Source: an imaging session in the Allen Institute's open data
# Four waves per flash: visual cortex in a mouse that brakes for changes but never reports them

This mouse could earn water by licking whenever a striped pattern changed orientation. She had 326 chances and took none. Yet she wanted the water: she drank all 37 drops that came free, starting about 0.3 s after each arrived. And she was awake, running 1.4 km in the hour at a median of 40 cm/s.

Her failure gives an unusually clean view of primary visual cortex (V1): thousands of flashes and hundreds of changes, seen during steady running, with almost no licking or reward mixed in. Each flash set off four waves of activity in partly different sets of neurons. One wave signalled the negative of the pattern that had just vanished, and another carried the pattern's identity across the blank. When the orientation changed, the upper layers doubled their response and the mouse briefly checked her stride. The change reached both her cortex and her legs without producing a lick.

## The circuit and the experiment

In the textbook account, signals from the thalamus enter V1 mainly in layer 4, pass up to layers 2 and 3, and leave for subcortical targets through layer 5. Local excitation and inhibition reshape them at each step.

Here 2,776 neurons were imaged in eight planes, 46 to 326 µm deep, under one patch of V1 about 400 µm wide. The mouse, a three-month-old female, made the calcium indicator jGCaMP8s in neurons of all classes, concentrated in their cell bodies. Most of these cells should be excitatory, but inhibitory cells are mixed in and cannot be told apart.

At this early stage of training, a grating appears for 250 ms, followed by 500 ms of grey. It repeats, here typically 12 times, and then turns by 90°. A free drop follows the first five changes, and after that one change in eleven if the mouse keeps missing. There were four gratings, two per orientation, the members of a pair being rotated by 180°. I infer from the cells' responses that each pair was a pattern and its negative, with light and dark bars swapped, and I use those terms below.

Each plane was sampled every 105 ms, but the samples fell at different moments in the 4,805 flashes, so averages resolve much finer timing. A faint trace of screen light confirmed that all planes were aligned with the stimulus to within about 20 ms.

## Each flash sets off four waves

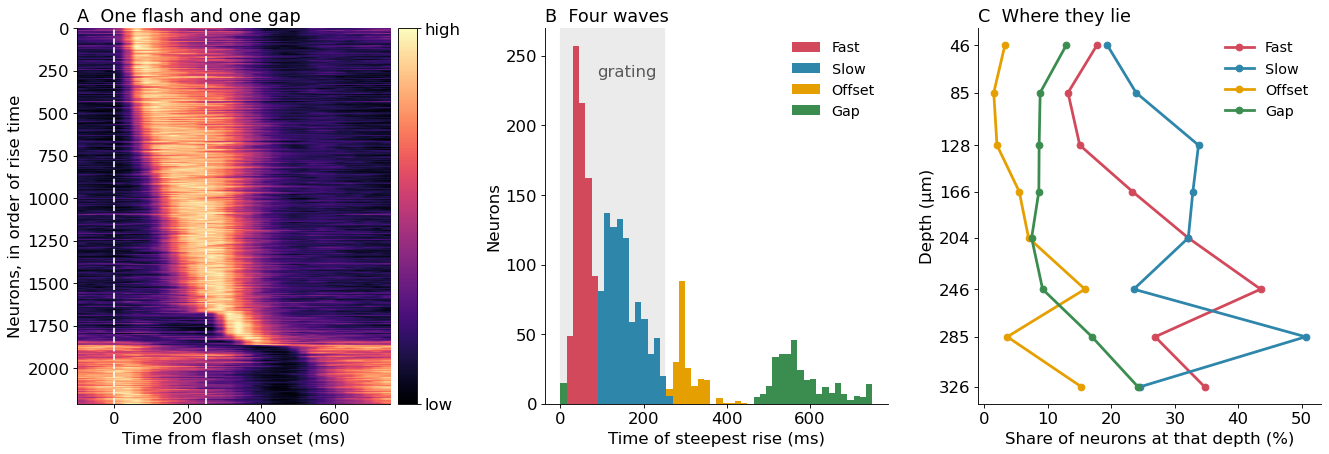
Four fifths of the neurons followed the flash cycle with a time course that repeated in independent halves of the trials. With flash times scrambled, one cell did. The moments at which the cells rose most steeply fell into four clusters (panels A and B).

Fast cells, 28% of all neurons, rose at a median of 51 ms after the grating appeared. Slow cells, 32%, rose at 146 ms and kept climbing until it disappeared. Offset cells, 7%, rose at 295 ms, just after it had gone. Gap cells, 12%, rose at 563 ms, on a blank screen. These groups describe timing and need not be cell types; fast and slow shade into each other. Still, 86% of cells kept their group between the two halves, and 93% kept it when the glow of surrounding tissue was subtracted more aggressively.

The first wave was the more selective. Fast cells gave the negative of their preferred grating only 15% of their best response, about the same as they gave the other orientation (17%). For slow cells the figures were 34% and 37%. Where the light and dark bars fell therefore mattered as much as their angle. A plausible reading is that fast cells reflect direct thalamic drive, while slow cells are recruited through other cortical neurons and pool several preferences.

Between the third and fourth waves the whole circuit went quiet. About 440 ms after flash onset, firing inferred from the calcium signal fell to 12% of its peak, a quarter of the level it regained later in the same blank. The lull came at 410 to 460 ms in all eight planes. Inhibition that outlasts excitation could cause it, as could a pause in thalamic input.

## A band of fast cells lies above a slow one

The share of neurons following the flashes grew from 47% at 85 µm to 98% at 285 µm. A similar gradient is known for drifting gratings (O'Herron and colleagues, 2020, PMC7092962).

The surprise was how abruptly timing changed with depth (panel C above). Fast cells grew steadily commoner down to 246 µm, where 44% of neurons were fast and 24% slow. Just 39 µm lower the balance reversed, to 27% fast and 51% slow. The median rise time of cells driven during the flash jumped from 57 to 124 ms, then returned to 77 ms at 326 µm. This fast, slow, fast alternation appeared in all four quadrants of the field.

My guess is that the band at 246 µm receives especially dense thalamic input, near the top of layer 4. Cell bodies at 326 µm were about a third larger in cross-section than those just above, which hints at the start of layer 5. Both depths are shallower than usually quoted for those layers, and no histology confirms them. Whatever the labels, planes only 40 µm apart gave very different pictures of how quickly V1 responds.

## A grating's disappearance looks like its negative arriving

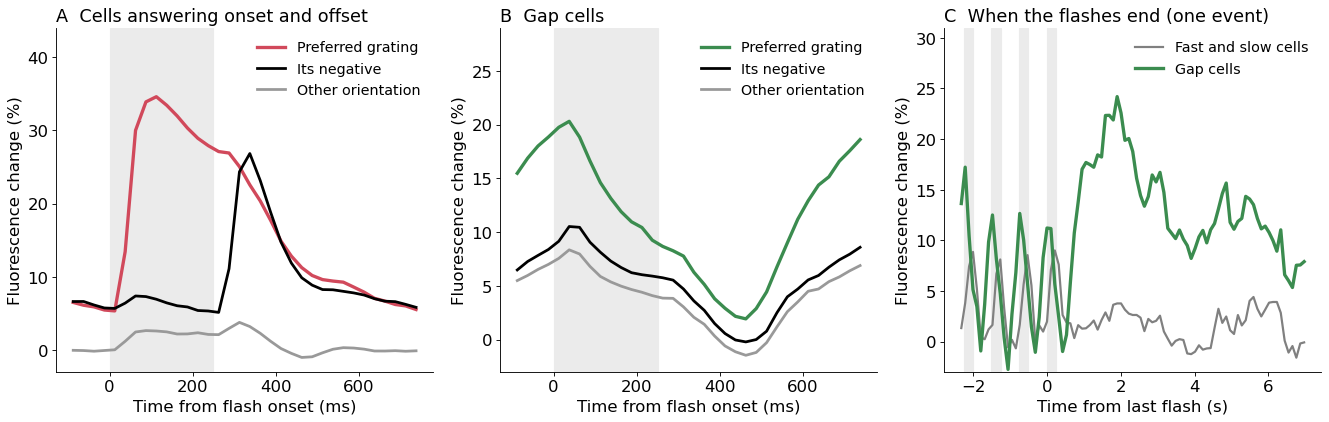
Some 324 neurons responded clearly both to the onset of a grating and to the offset of one. The two responses almost never favoured the same grating. In 90% of these cells the best offset response followed the negative of the grating that gave the best onset response, where chance would give 25%. In only 1.5% was it the same grating. The two preferences were measured on separate trials.

The two responses started alike, 30 to 40 ms after the screen changed (panel A). In the typical cell the offset response rose 87% as far as the onset response, but it was much briefer. These neurons made up 30% of the fast band at 246 µm, against 4% at 128 µm and 8% at 285 µm.

This is what a classical simple cell with transient inputs should do. Such a cell wants brightening in one strip of the visual field and darkening in the next. It gets both when its preferred grating replaces grey, and again when grey replaces the negative. These neurons thus report whether the light has just risen or fallen, and many fast and offset cells are one kind of cell caught at different moments. For a circuit reading them, each flash ends with a brief signal of the right orientation and the wrong contrast.

## Gap cells carry the grating across the blank

After the lull, gap cells climbed steadily until the next flash cut them off (panel B above). They were commonest in the deepest plane, at 24% of neurons, against 7 to 9% between 85 and 246 µm.

Their climb depended on what had just been shown, being twice as large after the preferred grating as after the others. In the last tenth of a second of grey, the 328 gap cells identified which of the four gratings had preceded it on 93% of held-out flashes, against 25% by chance. Equal numbers of slow or fast cells did as well, helped by calcium lingering from the flash. But the gap cells' signal was rising, and with the indicator's decay removed they still scored 86%, compared with 67 to 71% for the others. The climb was about five times that of the surrounding tissue, and it was equally large whether or not the mouse altered her pace.

A ramp before a predictable event invites the word anticipation, but a simple after-effect fits too. The selective activity needed no run of repeats: after a single flash of a new grating it already stood at 89% of its steady level. And when the session's last flash had passed, gap cells did not peak when the next one was due. They rose until about 1.9 s, to roughly twice their usual height (panel C). That happened only once, and it argues only against a precisely timed expectation.

Other work has found a late, orientation-selective depolarisation in mouse V1 that starts hundreds of milliseconds after a flashed grating and lasts about 2 s (Funayama and colleagues, 2015, PMC4537103). Gap cells may be related, although that study found no clear late response to flashes longer than 200 ms. Inhibitory VIP cells also ramp between familiar images in this task, and ramp further when one is omitted (Garrett and colleagues, 2020, PMC7043888), so some gap cells could be of that class.

The simplest mechanism, a rebound proportional to earlier suppression, found only weak support. On the first flash of a new grating, 64% of gap cells were dimmer during their preferred grating than during its negative, and by inferred firing only 53% were less active. They were, however, the most active group on a steady grey screen. I suspect they are tonically active neurons that most gratings suppress, and whose recovery is shaped by which inputs have just adapted.

## The upper layers amplify a change

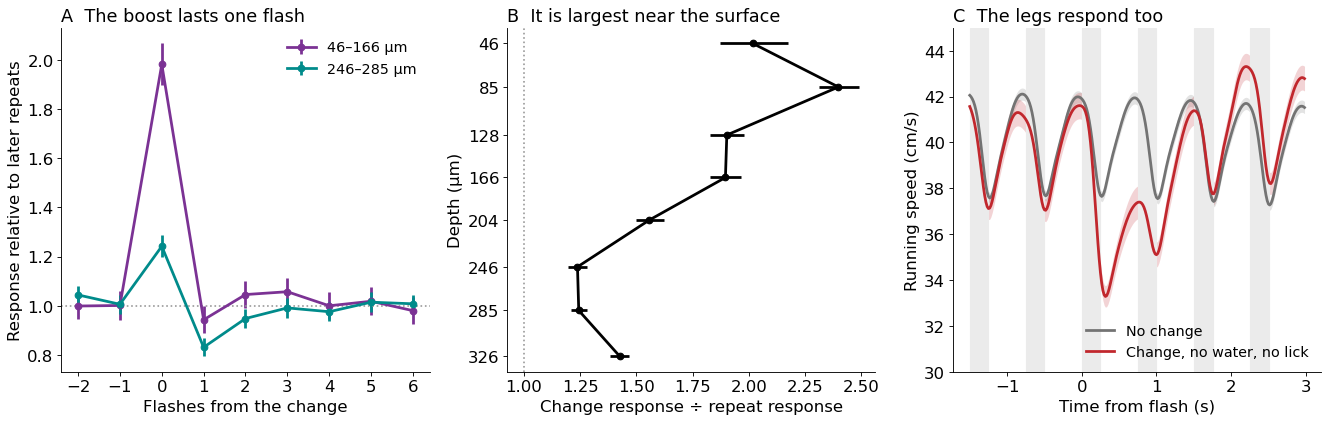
The first flash of a new orientation drove a significantly larger response than later repeats in 33% of neurons, and a smaller one in about 7%. The population distinguished a change from the flash before it on 95% of held-out trials, compared with 56% just before the flash appeared. The mouse did not miss for lack of a signal in V1.

The boost depended strongly on depth (panels A and B). Between 46 and 166 µm, inferred firing to a change was 1.98 times that to later repeats of the same grating (95% interval 1.92 to 2.05). At 246 to 285 µm the ratio was only 1.24 (1.21 to 1.28), and at 326 µm about 1.4. Total fluorescence, which includes calcium left from earlier flashes, gave smaller ratios in the same order, 1.51 in the upper planes and 1.20 at 246 to 285 µm. The difference held among cells strongly driven by repeats: the typical upper cell gained 52% for its preferred grating, and the typical deeper one 2%. It also held on changes when the mouse did not slow down.

One flash used up the whole boost. At 246 to 285 µm the second flash even undershot, to 83% of the steady level, before responses recovered over the next two. A longer run of the old grating, across the range of 10 to 42 flashes, did not significantly enlarge the response to the new one.

This looks like adaptation that sets in after one exposure and accumulates along the path through cortex. The middle depths report the grating fairly faithfully, while the upper layers halve their response to what they have just seen. Depression of the synapses between them would be enough. A true surprise signal may contribute, but this stimulus sequence cannot separate it from release of adaptation.

## The legs register what the tongue ignores

The mouse slowed at each flash, by an average of 3.8 cm/s, and sped up again in the blank. At a change she slowed by 7.6 cm/s and took more than a second to recover (panel C above). These were changes without water or licking. The extra braking emerged about 170 ms after the flash, appeared in every quarter of the session, and was absent when a scheduled trial left the grating unchanged (2.9 cm/s).

The size of V1's response did not predict this braking. For a given grating and starting speed, changes that evoked more cortical activity were not followed by reliably harder braking (correlation below 0.1 over 323 changes). Across gratings the relation ran backwards. She braked by 10.7 cm/s for changes to one orientation and 4.5 cm/s for the other, yet the orientation that slowed her more drove this patch of V1 27% less. Ordinary repeats showed the same bias, at 4.9 and 2.0 cm/s, so a change roughly doubled the braking for either orientation.

Braking therefore does not simply follow the summed activity of these neurons. It could be an orienting reflex, perhaps through the superior colliculus, or an early learned expectation of water. Either way, a score of zero licks conceals a nervous system that distinguishes changes and acts on them.

## Stopping to drink removes most of the slow wave

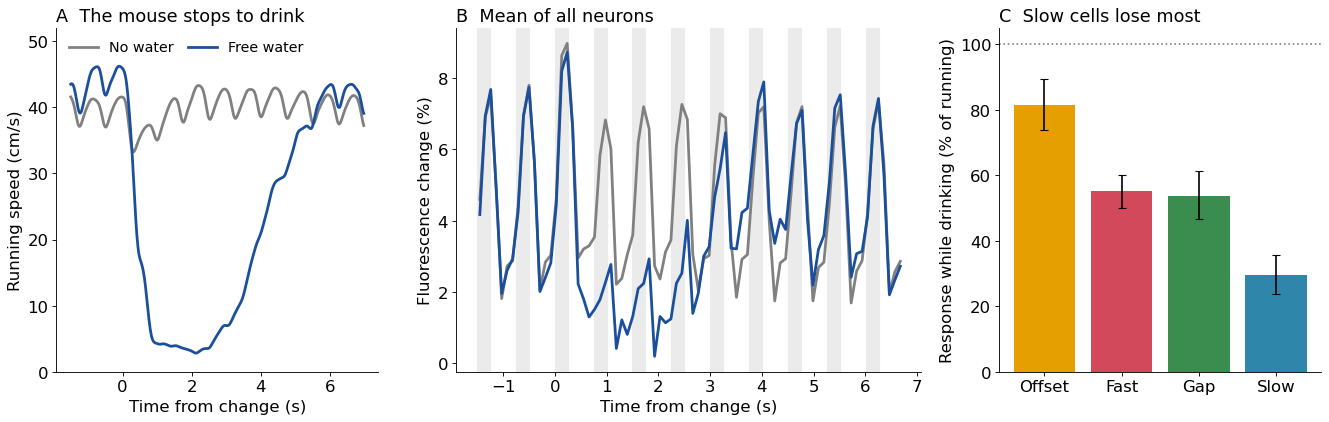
The 32 free drops after the warm-up brought the mouse down to about 4 cm/s. (For unknown reasons, she was running about 5 cm/s faster than usual just before them.) Over the next three flashes, the population's response fell to 47% of that after unrewarded changes, and it recovered by about 4 s. Running is known to raise visual responses in V1 (Pakan and colleagues, 2016, PMC5030095), but here the waves were affected unequally. Slow cells kept only 29% of their response, fast cells 55%, gap cells 54% and offset cells 81%. The survival of the offset response argues against closed eyes or lost focus as the main cause.

Part of the slow cells' extra loss was delay. Their fluorescence reached half height at about 210 ms instead of 140 ms, while fast cells rose on time. At their peaks the two waves differed less, keeping 43% and 52%.

Individual cells moved in both directions: 45% became less active and 16% more active. The slow plane at 285 µm was hit hardest, with 72% of cells falling and 5% rising. At 128 µm the two were nearly balanced, at 28% and 24%.

Slowing explains part of this. In 25 brief slowdowns without licking, slow cells kept 46% of their response and fast cells 63%, and the same neurons tended to rise or fall as during drinking (correlation 0.45). Above 20 cm/s, extra speed hardly mattered. The population response stayed within about 3%, and although 29% of cells declined with speed and 10% increased, speed explained only 0.2% of a typical cell's variation.

The effect of locomotion thus levelled off at a modest pace. If the slow wave is built by recurrent excitation, a small loss of excitability on stopping would delay and shrink it more than the first volley, as observed. That mechanism is a guess, and reward, licking and arousal cannot be fully separated from stopping.

## Preferences are intermingled, and sometimes the whole patch sees the negative

Depth mattered greatly in this circuit, but sideways position said little about a cell's preference. Among fast and slow cells, neighbours 20 to 50 µm apart preferred the same grating in 27% of pairs, barely above the 26% expected from random placement. Their shared flash-to-flash fluctuations were weak, with a correlation of 0.021 that fell to 0.010 beyond 200 µm.

Cells preferring the same grating correlated at 0.027, and cells preferring a grating and its negative at only 0.004. This looks like selective wiring, but most of the difference came from a see-saw shared by the whole patch. On 10% of 1,675 repeats of one orientation, the cells that preferred the negative responded more than those that preferred the grating on the screen. Upper and deep planes flipped together. For the other orientation this never happened in 1,651 repeats.

Eye movements are the likely cause, although gaze was not measured. Head-fixed mice move their eyes mostly sideways, and a shift of one bar's width would turn vertical stripes into their negative while leaving horizontal stripes unchanged. With the see-saw removed, like-tuned cells correlated at about 0.016 and opposite ones at 0.011, while the effect of distance was untouched. Only that small remainder is left for selective connections or shared inputs to explain.

## How far this reaches

These measurements come from one hour in one mouse, without a measure of pupil size or gaze. Responses shrank by 22 to 36% between the first and last quarters, depending on the measure. The focus moved by at most 1.5 µm, but the cells dimmed, so bleaching and habituation cannot be separated. All four waves and the change boost persisted to the end.

The session cannot say why she did not lick. It does show that a stimulus trace spanning the blank and a strong change signal in the upper layers can both be present in V1 while the task goes entirely unperformed.

